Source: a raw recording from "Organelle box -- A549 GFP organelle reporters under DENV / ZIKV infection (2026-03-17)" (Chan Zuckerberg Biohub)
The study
Live A549 human lung adenocarcinoma cells, each well carrying one GFP-tagged organelle marker, were imaged in 3D on a spinning-disk confocal in two uninfected wells, a Dengue-virus well and a Zika-virus well.

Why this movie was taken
It is one of 8 Zika fields (well D1) in a systematic collection for this marker, which also has 9 Dengue fields (C1) and 18 uninfected fields (A1, B1); it was not chosen for what it shows and may be uneventful. Left: GFP-tagged NPM1, a nucleolus marker, as a maximum projection that may not span the whole cell depth (gamma 0.7; brightest parts can saturate). Right: label-free phase, one plane, reconstructed from brightfield. 0.353 µm per pixel. Five frames, at 0, 6, 12, 18 and 24 h after the first; filming began a few hours after virus was added, exact delay and dose not given. No channel reports which cells are infected. Cells can move, divide or detach unseen between frames. Contrast is fixed across the set; bleaching, drift and focus are uncorrected. Fields of one well may overlap and are not independent replicates.

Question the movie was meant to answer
Do the NPM1-GFP signal and the cells' appearance in phase change over 24 h in a Zika-virus-treated well, and does any change differ from uninfected or Dengue wells?

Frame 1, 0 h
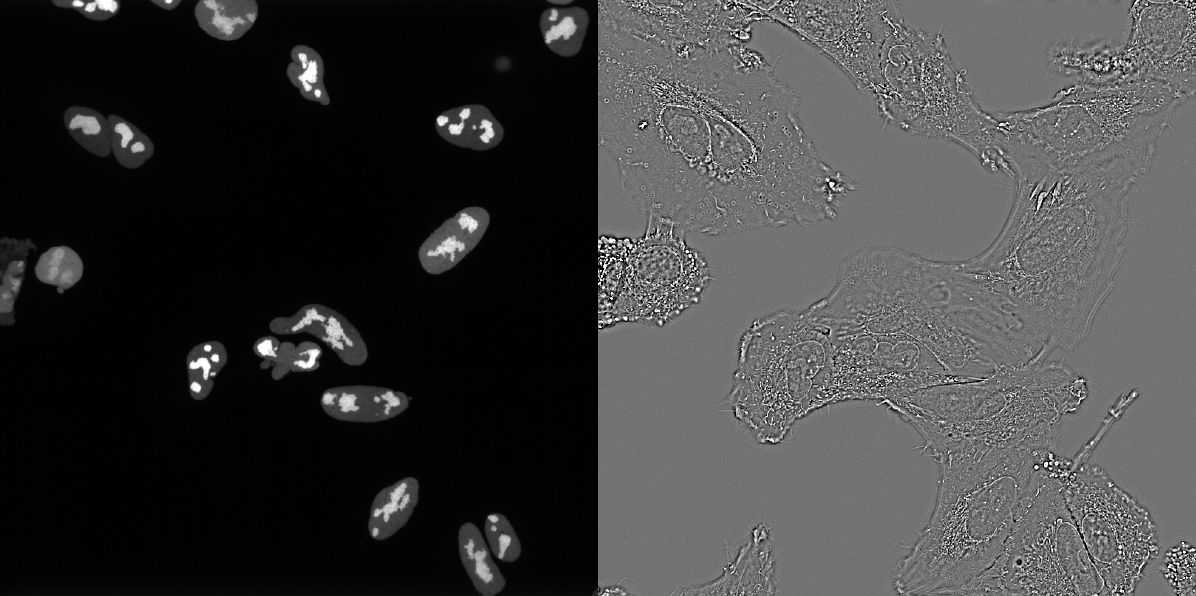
These A549 cells make ribosomes in their nucleoli, where RNA polymerase I transcribes rRNA and NPM1 helps form the outer granular layer in which subunits mature. NPM1 exchanges between that condensate and the nucleoplasm, so its distribution reports nucleolar organisation: in other work, blocking rRNA synthesis rounds up nucleoli, and several stresses release NPM1 into the nucleoplasm. Zika virus copies its RNA on ER membranes in the cytoplasm, but flavivirus capsid proteins can enter nucleoli, so the experiment asks whether infection disturbs this compartment.

A few hours after virus addition, most cells keep NPM1 concentrated in nucleoli above a dimmer nucleoplasmic pool. Many nucleoli are branched and lobed, consistent with active ribosome production, and the cells are spread and attached, with open space around them. The population is already varied. One nucleus is broken into lobes and blebs yet retains intense nucleoli, probably reflecting an earlier faulty division; a broad, flat cell holds two closely apposed nuclei. At one edge, a compact, granular cell has weak nucleolar contrast, and its neighbour shows NPM1 signal outside well-defined nucleoli, perhaps from stress or a recent mitosis. Such oddities also occur in uninfected cancer cells, and nothing here identifies which cells are infected.

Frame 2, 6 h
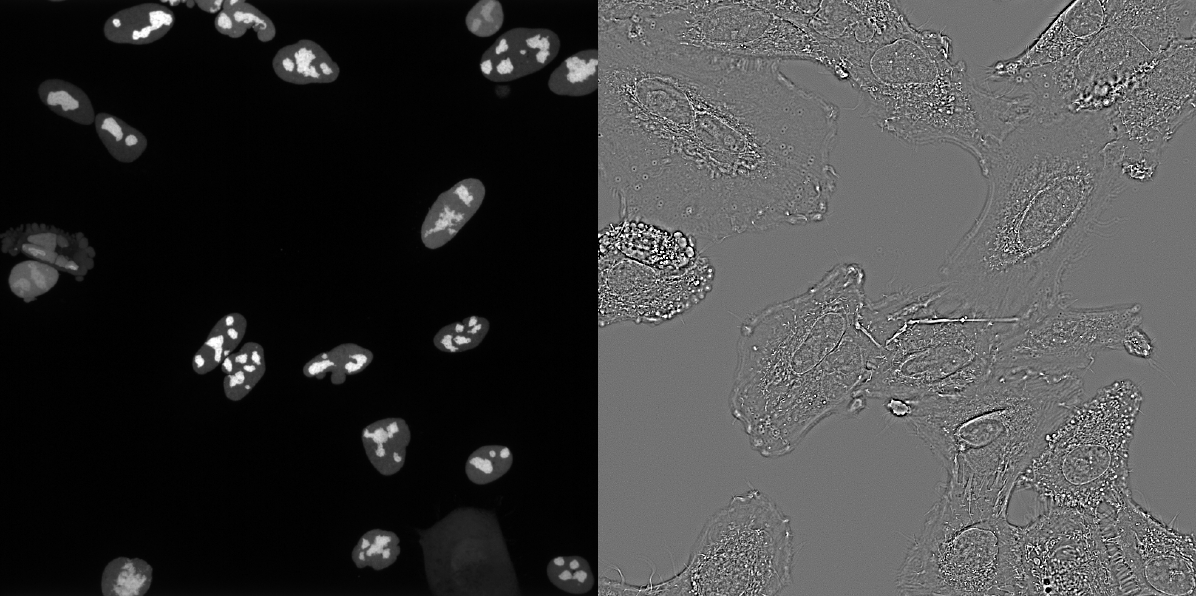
One cell has probably entered mitosis: an attached polygonal cell now has dim NPM1 throughout its body and no nucleoli, with only a slightly brighter patch where its nucleus would lie. Cells take nucleoli apart as chromosomes condense, and once the nuclear envelope opens NPM1 spreads through the cytoplasm. A damaged or weakly expressing cell could look similar, as the chromosomes are not clearly outlined.

Most other cells keep NPM1 in well-separated nucleoli, many of them lobed, so this interval brings no field-wide nucleolar rounding or NPM1 release; ribosome assembly probably continues. The cells have migrated and changed shape enough that many cannot be matched over six hours. The lobed, blebbed nucleus appears to persist with fewer protrusions and strong nucleoli, so its abnormal shape is not an imminent collapse. The broad cell still holds two nuclei, now slightly apart.

More of the coarsely granular edge cell is now in view: it holds several nuclear bodies, two with bar-shaped nucleoli, and faint NPM1 still reaches its ragged margin, as at 0 h. Its neighbour's nucleolar contrast stays weak. Nucleoli usually re-form within a couple of hours of mitosis, so stress or damage now seems likelier than recent division. None of these cells can be called infected.

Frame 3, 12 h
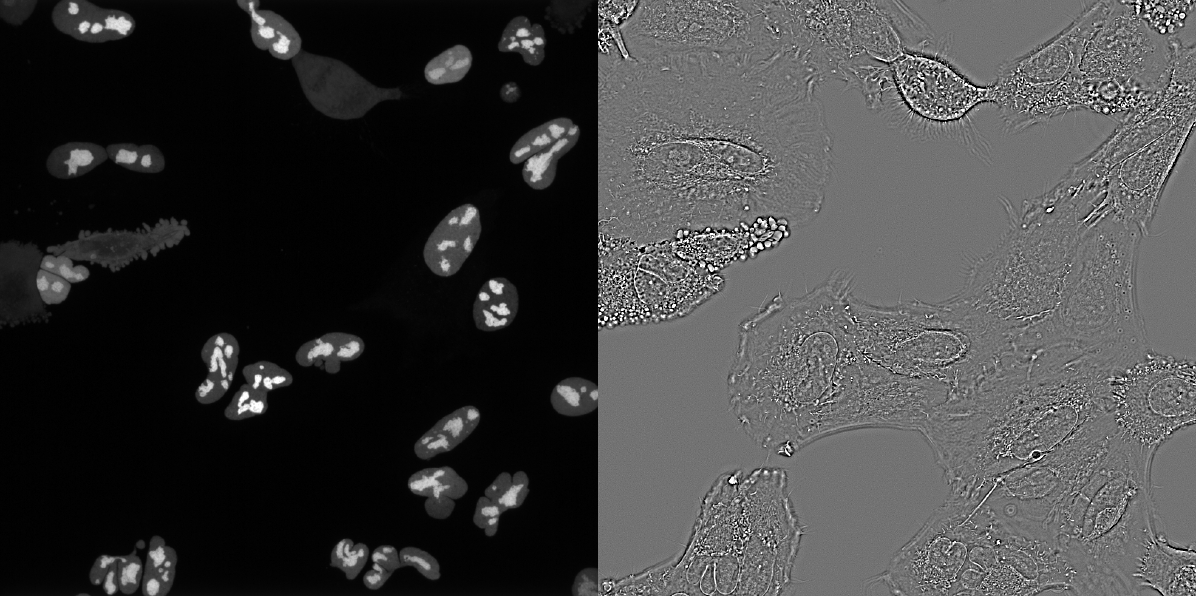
One cell is in metaphase. It has narrowed and rounded up on retraction fibres, its NPM1 is spread evenly through the cell, and a dark bar about 10 µm long crosses it where the packed chromosomes exclude the protein. At 6 h an oval nucleus with normal nucleoli lay here, so this is probably that cell dividing. The dim polygonal cell of 6 h is gone and two new nuclei, one pinched and one curved, lie near its place; they may be its daughters.

Most interphase cells still hold NPM1 in irregular, branched nucleoli, so ribosome assembly probably continues, while nuclear shape changes more. Several nuclei are now cleft or multilobed, and one of a close pair has gone from oval to pinched in two, apparently without dividing. Zika's replication membranes gather beside the nucleus in A549 cells (PMC13288479) and might press on it, but faulty division, crowding, migration or overlap in projection could also explain this; the long-lived blebbed nucleus shows that such shapes can predate this interval.

The granular edge cell has a long, beaded margin, diffuse dim signal and no clear nucleoli. Its neighbour's single nucleus has become two touching bodies, one with a side lobe, with distinct, rounder nucleoli. Diffuse NPM1 fills cytoplasm alongside, so a missed or incomplete division is possible there.

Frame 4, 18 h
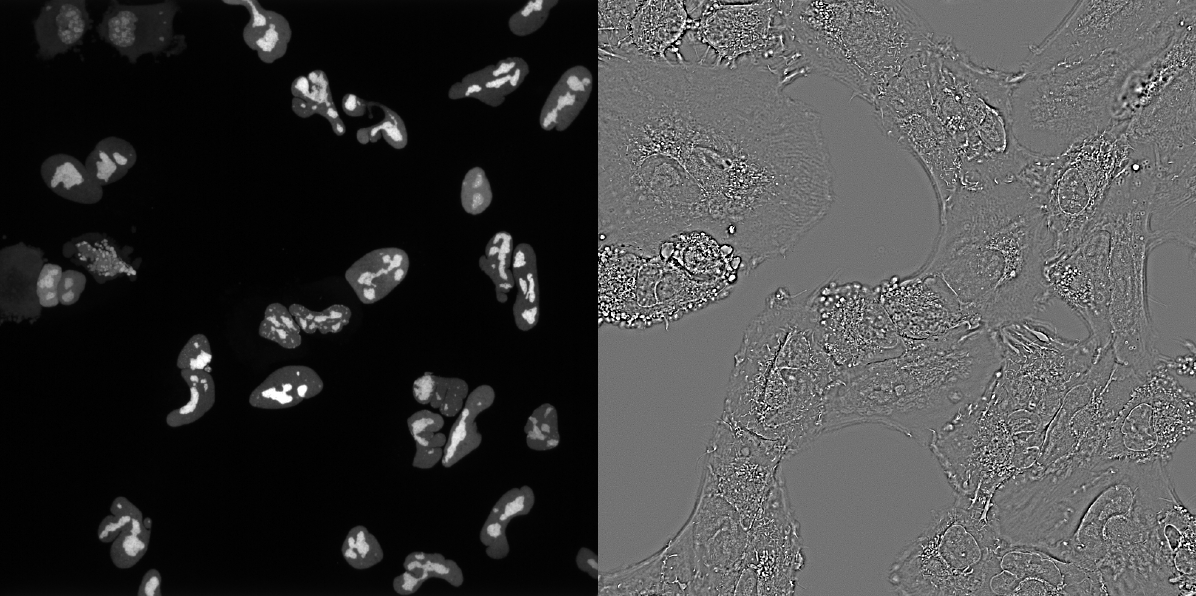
Recent divisions now show as daughter pairs at different stages of rebuilding nucleoli. A dim pair near the top edge, still joined by a narrow neck in phase, has round nuclei packed with small NPM1 bodies, a pool of NPM1 in the cytoplasm and a few cytoplasmic foci, as expected just after mitosis. A second pair, compact and granular in phase, is further on: its nuclei carry many small NPM1 foci alongside larger, irregular nucleoli, so prenucleolar bodies have not fully merged. It lies near the place of the blebbed nucleus, no longer identifiable, so that cell may be the parent.

Where the metaphase cell stood at 12 h there are now two contorted nuclei with bright nucleoli. They are probably its daughters: one is cleft into lobes, and the other consists of lobes joined by a thin strand. This favours a faulty division or poor nuclear reassembly, since the nucleus here was a smooth oval at 6 h, although later pulling by the cytoskeleton is possible. In infected neural progenitors Zika raises the rate of abnormal mitoses (PMC5180086), but whether this cell was infected is unknown.

Most other cells keep NPM1 in bright, branched nucleoli. One oval nucleus has raised nucleoplasmic signal and faint nucleoli, resembling one at 12 h, so any NPM1 redistribution is confined to few cells. The granular edge cell has withdrawn into a compact, bubbly body with clumped NPM1, suggesting degeneration, while its neighbour keeps distinct nucleoli.

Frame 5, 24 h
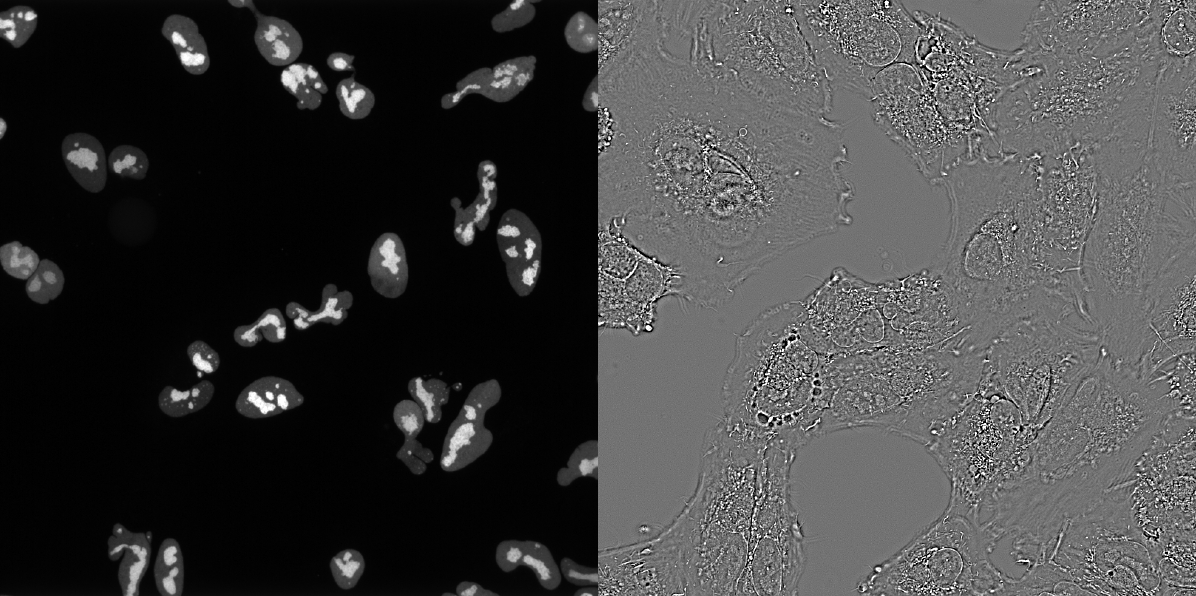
The probable daughter nuclei near the centre have finished rebuilding their nucleoli: their many small NPM1 foci have merged into one or two thick, branched bodies each, supporting recent division. Yet both nuclei are now strongly lobed, so contortion can develop or deepen within hours while nucleolar assembly proceeds. It can also partly relax: the strand-linked nucleus, a probable daughter of the 12 h metaphase cell, has a rounder main body, though a thin tether to its smaller lobe persists. Elsewhere another nucleus is now drawn out into a round part with a nucleolus and a dim, tethered lobe with almost none. NPM1 is therefore shared unequally between such lobes.

One cell now has a ring of round, vacuole-like bodies around its nuclear region, where two formerly touching lobes lie apart with bright nucleoli. Zika can swell ER into vacuoles (PMC6971992), but endocytic vacuoles, lipid droplets or general stress remain possible. The broad cell's two nuclei, nearly equal at the start, are now clearly unequal, about 163 and 85 µm² in projection.

The granular edge cell's diffuse signal has gone, so it probably detached or left view. The dim top pair and the faint-nucleolus oval nucleus cannot be followed. Most cells still concentrate NPM1 in irregular nucleoli after 24 h, so infection, if present, has not dismantled them here.

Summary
A549 cells concentrate NPM1 in nucleoli, where ribosomal subunits mature, while a dimmer pool exchanges through the nucleoplasm. At 0 h most nucleoli were already bright and irregular, and nuclei were mostly smooth ovals, apart from a blebbed nucleus and a cleft one. At 6 h NPM1 stayed nucleolar except in a few cells, one probably entering mitosis. By 12 h several nuclei were cleft or pinched, and by 18–24 h many were lobed. Nucleoli persisted inside most lobes, so ribosome assembly probably continued, although NPM1 location does not measure rRNA synthesis.

The cells kept dividing. One was in metaphase at 12 h, with NPM1 dispersed and excluded from the chromosome plate; an oval nucleus lay there at 6 h and two contorted nuclei, one strand-linked, at 18 h. Two other daughter pairs were rebuilding nucleoli at 18 h, and by 24 h one had merged its foci into thick, branched nucleoli. Nuclei in view rose from about 17 to 31, through division, migration or both. One granular cell probably degenerated and was gone by 24 h.

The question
This movie answers the question partly. NPM1 shows no general loss, dispersal or nucleolar rounding. The median nucleolus-to-nucleoplasm ratio was about 5 at 0–6 h and 4.2–4.4 later, within the 3.9–5.2 of three uninfected fields. In neural progenitors, by contrast, Zika lowered this ratio by about 40% (PMC5709411). Much of the diffuse signal is mitotic or just post-mitotic, and uninfected wells show such cells too.

Nuclear shape does change. Scored with labels hidden, lobed nuclei rose from 2 of 12 at 0 h to 8 of 18 at 24 h here, and from 1 of 8 to 15 of 27 in a second Zika field. Three uninfected fields ended at 7 of 18, 3 of 21 and 7 of 25, and one Dengue field at 9 of 12. Lobing was thus commoner in the virus fields, but one uninfected field came close. Uninfected fields reached similar crowding, so density alone is a weak explanation. With few fields, one well per virus and infection unmarked, a viral cause is suggested, not shown, and nothing separates Zika from Dengue. Phase shows a more crowded layer and one vacuolated cell at 24 h, but no widespread cell death.

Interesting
Nuclei become lobed while nucleoli stay assembled, and nucleoli often run along the lobes (12–24 h). Cytoskeletal or ER forces, or faulty division, may reshape nuclei without stopping nucleolar assembly. The change is clear; its cause is not. Score nuclear shape blind against local density in all fields, then add viral envelope, lamin, ER and tubulin labels with shorter intervals.

Lobing may arise at mitosis. A smooth nucleus at 6 h gave way to a metaphase cell at 12 h and two contorted nuclei at 18 h, and another daughter pair is strongly lobed at 24 h. I am confident of the metaphase, fairly confident of the lineage and less so that division caused the lobing. Zika disturbs mitosis in neural progenitors (PMC5180086), but uninfected A549 daughters can also be lobed. Film histone and lamin every few minutes through mitosis.

One cell gains a ring of vacuole-like bodies between 18 and 24 h, around two nuclear bodies that touched at 18 h and now lie apart. This could be ER swelling, endocytic vacuoles or lipid droplets. The bodies are clear; a viral origin is a guess. Test with ER, endosome and lipid markers plus viral RNA staining.

